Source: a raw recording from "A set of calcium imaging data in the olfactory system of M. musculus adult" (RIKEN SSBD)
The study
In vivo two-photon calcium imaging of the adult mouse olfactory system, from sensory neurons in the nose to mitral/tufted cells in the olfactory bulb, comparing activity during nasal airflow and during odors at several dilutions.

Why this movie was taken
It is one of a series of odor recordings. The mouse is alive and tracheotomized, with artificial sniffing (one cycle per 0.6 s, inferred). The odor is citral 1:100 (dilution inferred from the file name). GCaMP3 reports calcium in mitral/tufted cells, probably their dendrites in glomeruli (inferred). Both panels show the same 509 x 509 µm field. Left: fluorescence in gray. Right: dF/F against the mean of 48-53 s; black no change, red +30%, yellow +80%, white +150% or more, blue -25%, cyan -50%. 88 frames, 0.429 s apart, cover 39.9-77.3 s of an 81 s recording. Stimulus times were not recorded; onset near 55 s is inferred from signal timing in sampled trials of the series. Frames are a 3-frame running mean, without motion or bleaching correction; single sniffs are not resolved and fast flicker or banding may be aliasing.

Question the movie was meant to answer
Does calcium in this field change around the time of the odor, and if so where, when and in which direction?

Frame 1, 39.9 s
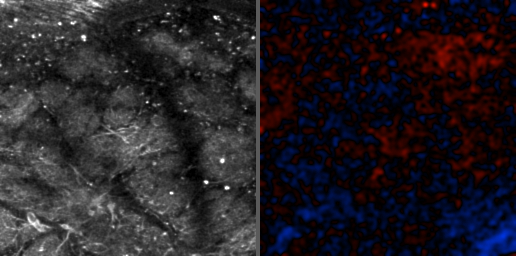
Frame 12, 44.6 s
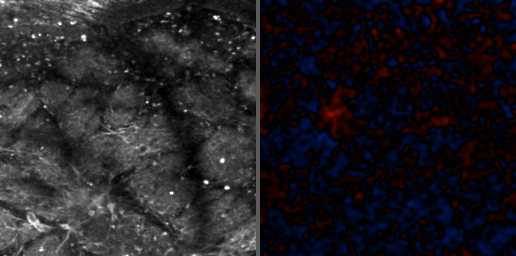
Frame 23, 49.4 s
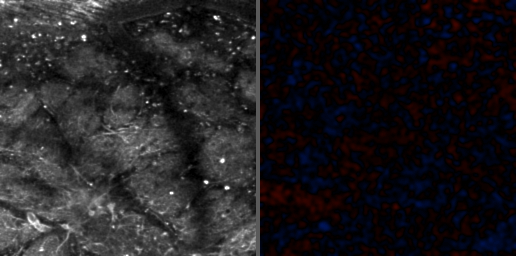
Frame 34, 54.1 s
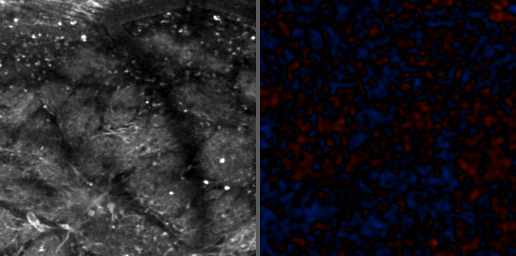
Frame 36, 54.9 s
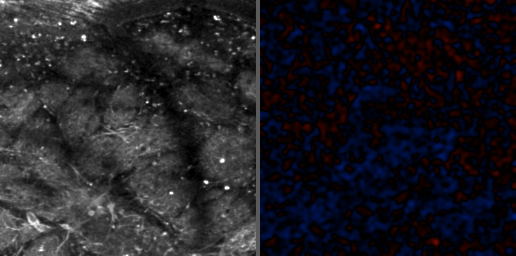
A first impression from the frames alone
The post-citral map partly reuses glomeruli that were active before the odor. Frames: the glomerulus that rose alone at 44.6-45.1 s lies where lasting after-activity sits from 68.7 to 77.3 s. The upper group across the vessel, raised at 39.9 s and faintly at 42.9 and 45.9 s, is raised again after odor, as is tissue near the far corner that rose at 45.1 s. Inference: the after-response may not be a new odor code. It may be stronger spontaneous or airflow-driven activity in a preferred set of glomeruli, released when citral ends. The match is by eye and pre-odor signals are only a few percent, so chance overlap is possible.

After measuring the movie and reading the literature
Sniff-driven glomeruli change most after citral
The bulb patches that stay bright after citral are not a replay of random flickers seen before it, but in two trials of one field the tissue that already pulsed with each artificial sniff was the tissue most likely to end up brighter or dimmer afterwards.

What could not be tested comes first: no air-only trial, other odor or airflow trace was available, so neither the cause nor odor specificity is established. All counts are from one field and two citral trials.

When the citral response collapses near 68 s, some glomeruli stay raised and others fall below baseline. This map repeats in the second trial (r=0.95) and does not resemble the odor map. Was it already present before the odor?

One of three cited coincidences is a real slow event. The left glomerulus rose 11% at 45.1 s, but it also responds throughout citral, so it was not released at offset, and trial 6 has no match. As whole maps, those frames predict nothing (r=-0.01). The other two coincidences are sniffing seen through slow sampling: an apparent 0.66 Hz oscillation, exaggerated in the less-averaged first frame, with opposite sign in the two trials (upper group +15.5% and -9.9%).

Slow spontaneous patterns matched the after-map in trial 5 (2.9-3.3 times null) but not trial 6 (1.1), and the match leaned on a few seconds. The claim of a preferred spontaneous set therefore fails to repeat.

The sniff-locked component does better. Its map is nearly identical across trials (|r|=0.96). Of 78 tiles, 20 of the 26 most sniff-locked changed by more than 8% after citral (12 up, 8 down), against 3 of the 26 least locked. Across trials it predicts the size of the after-change (r=0.42, 0.34) but not of the odor response (0.04, -0.04). Relative to each tile's own level, the oscillation grew in 15 of 21 raised tiles and in 0 of 10 lowered ones.

Several measurements count against a clean airflow story. Sniff amplitude does not predict direction. It also correlates with pre-odor drift (r=0.25, 0.17), though a partial rho of 0.56 and 0.41 remains. The oscillation change also appears at 1.0 Hz, so it is not specific to sniffing. The brightest after-glomerulus is barely sniff-locked.

Seen: a repeatable after-map concentrated in sniff-locked tissue. Inferred: an aftereffect on airflow-driven activity. Residual citral, a flow change at valve closure, or generally variable tissue could explain it. The nearest opened paper, PMC3610170, already shows sniff-following M/T activity and apparent offset responses; only the tile-level link is possibly new. The probable source paper could not be opened, so it may already contain this.

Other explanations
A. Preferred spontaneously active glomeruli released at offset (the reader's reading), about 8%. For: trial 5 slow energy on the after-map 2.9-3.3 times null, p=0.004-0.008, map r up to 0.40 at about 46-47 s. Against: trial 6 ratio 1.1, p=0.42; trial 5 falls to p=0.10 without a few-second window. Positive slow peaks above 6% have mean after-rank 0.45 (n=17) and 0.60 (n=20), while negative peaks rank 0.75 and 0.68.
B. Chance overlap for the left glomerulus: plausible, one clear event in two trials.
C. Generic variability (responsive or in-focus tissue varies more in every way), about 30%, raised after the drift control. For: drift correlation and lack of frequency specificity. Against: no correlation with |odor|; partial rho 0.56/0.41 remains.
D. Motion or focus, about 5%. Drift at most 0.45 px; both signs follow glomerular borders.
E. Residual citral or a flow change at valve closure: may coexist with any of these, about 25%, untestable without a stimulus trace.

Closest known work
Nearest opened: PMC3610170 (GCaMP2 M/T glomeruli, awake vs anesthetized; passages). Same: M/T activity without odor follows sniffing, and offset can give apparent responses through sniff bursts. Differs: here sniffing is artificial (inferred fixed rate). What is left as new: a tile-level link between the pre-odor sniff map and the post-odor change, not in the passages read.
PMC7378796 (opened, passages): sniff-locked M/T and OSN calcium; no after-map seen.
PMC3578271 (opened, passages): OFF responses in juxtaglomerular neurons; no spontaneous neuropil transients except with deep breaths.
PMC4585128 (opened, passages): habituation after 30 s odor, placed in the periphery; tests later odor responses.
PMC3027679 (opened, passages): airflow patterns M/T cells in rat; cells whose odor response changed with flow were not systematically those whose spontaneous activity did.
PMC3761593 (Patterson 2013, 'odor afterimage'): NOT opened, not in the open collection; title seen in a check.

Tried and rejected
Pre-odor PCs: only trial 5 PC3 (r=-0.36) matched the after-map, none of four in trial 6. Slow-SD map: r=0.15-0.23 raw, 0.07-0.19 after F0 control, p 0.013-0.19; weak. Signed sniff amplitude, mask excluding right edge: p=0.04-0.12; signed pixel r 0.17-0.21 in the final mask, tile rho -0.06 and -0.09, so no positive prediction is claimed. Phase axis fitted on trial 5, tested on trial 6: r=0.46, p=0.012, one direction only. Leave-one-region-out: link weakest without the upper group (0.32, p=0.003; 0.20, p=0.04). Drift control positive and 1.0 Hz control not clean: both against a specifically airflow-driven reading. Sniff-lock change within the pre period does not follow the after-map (rho -0.06). Positive control: trial 5 after-map predicts trial 6's. Script errors in checks were rerun as 19 and 25. No multiplicity correction; tiles are neighbors and not independent; the amplitude-vs-size test was devised after seeing the maps.

PROCESSING. The 3-frame mean keeps 0.187 of the sniff rhythm and frame 1 keeps more, which did create the 39.9 s coincidence. It could not plausibly create the after-map: levels with the rhythm regressed out give the same link. All values come from 8-bit, gamma-decoded, lightly smoothed frames.

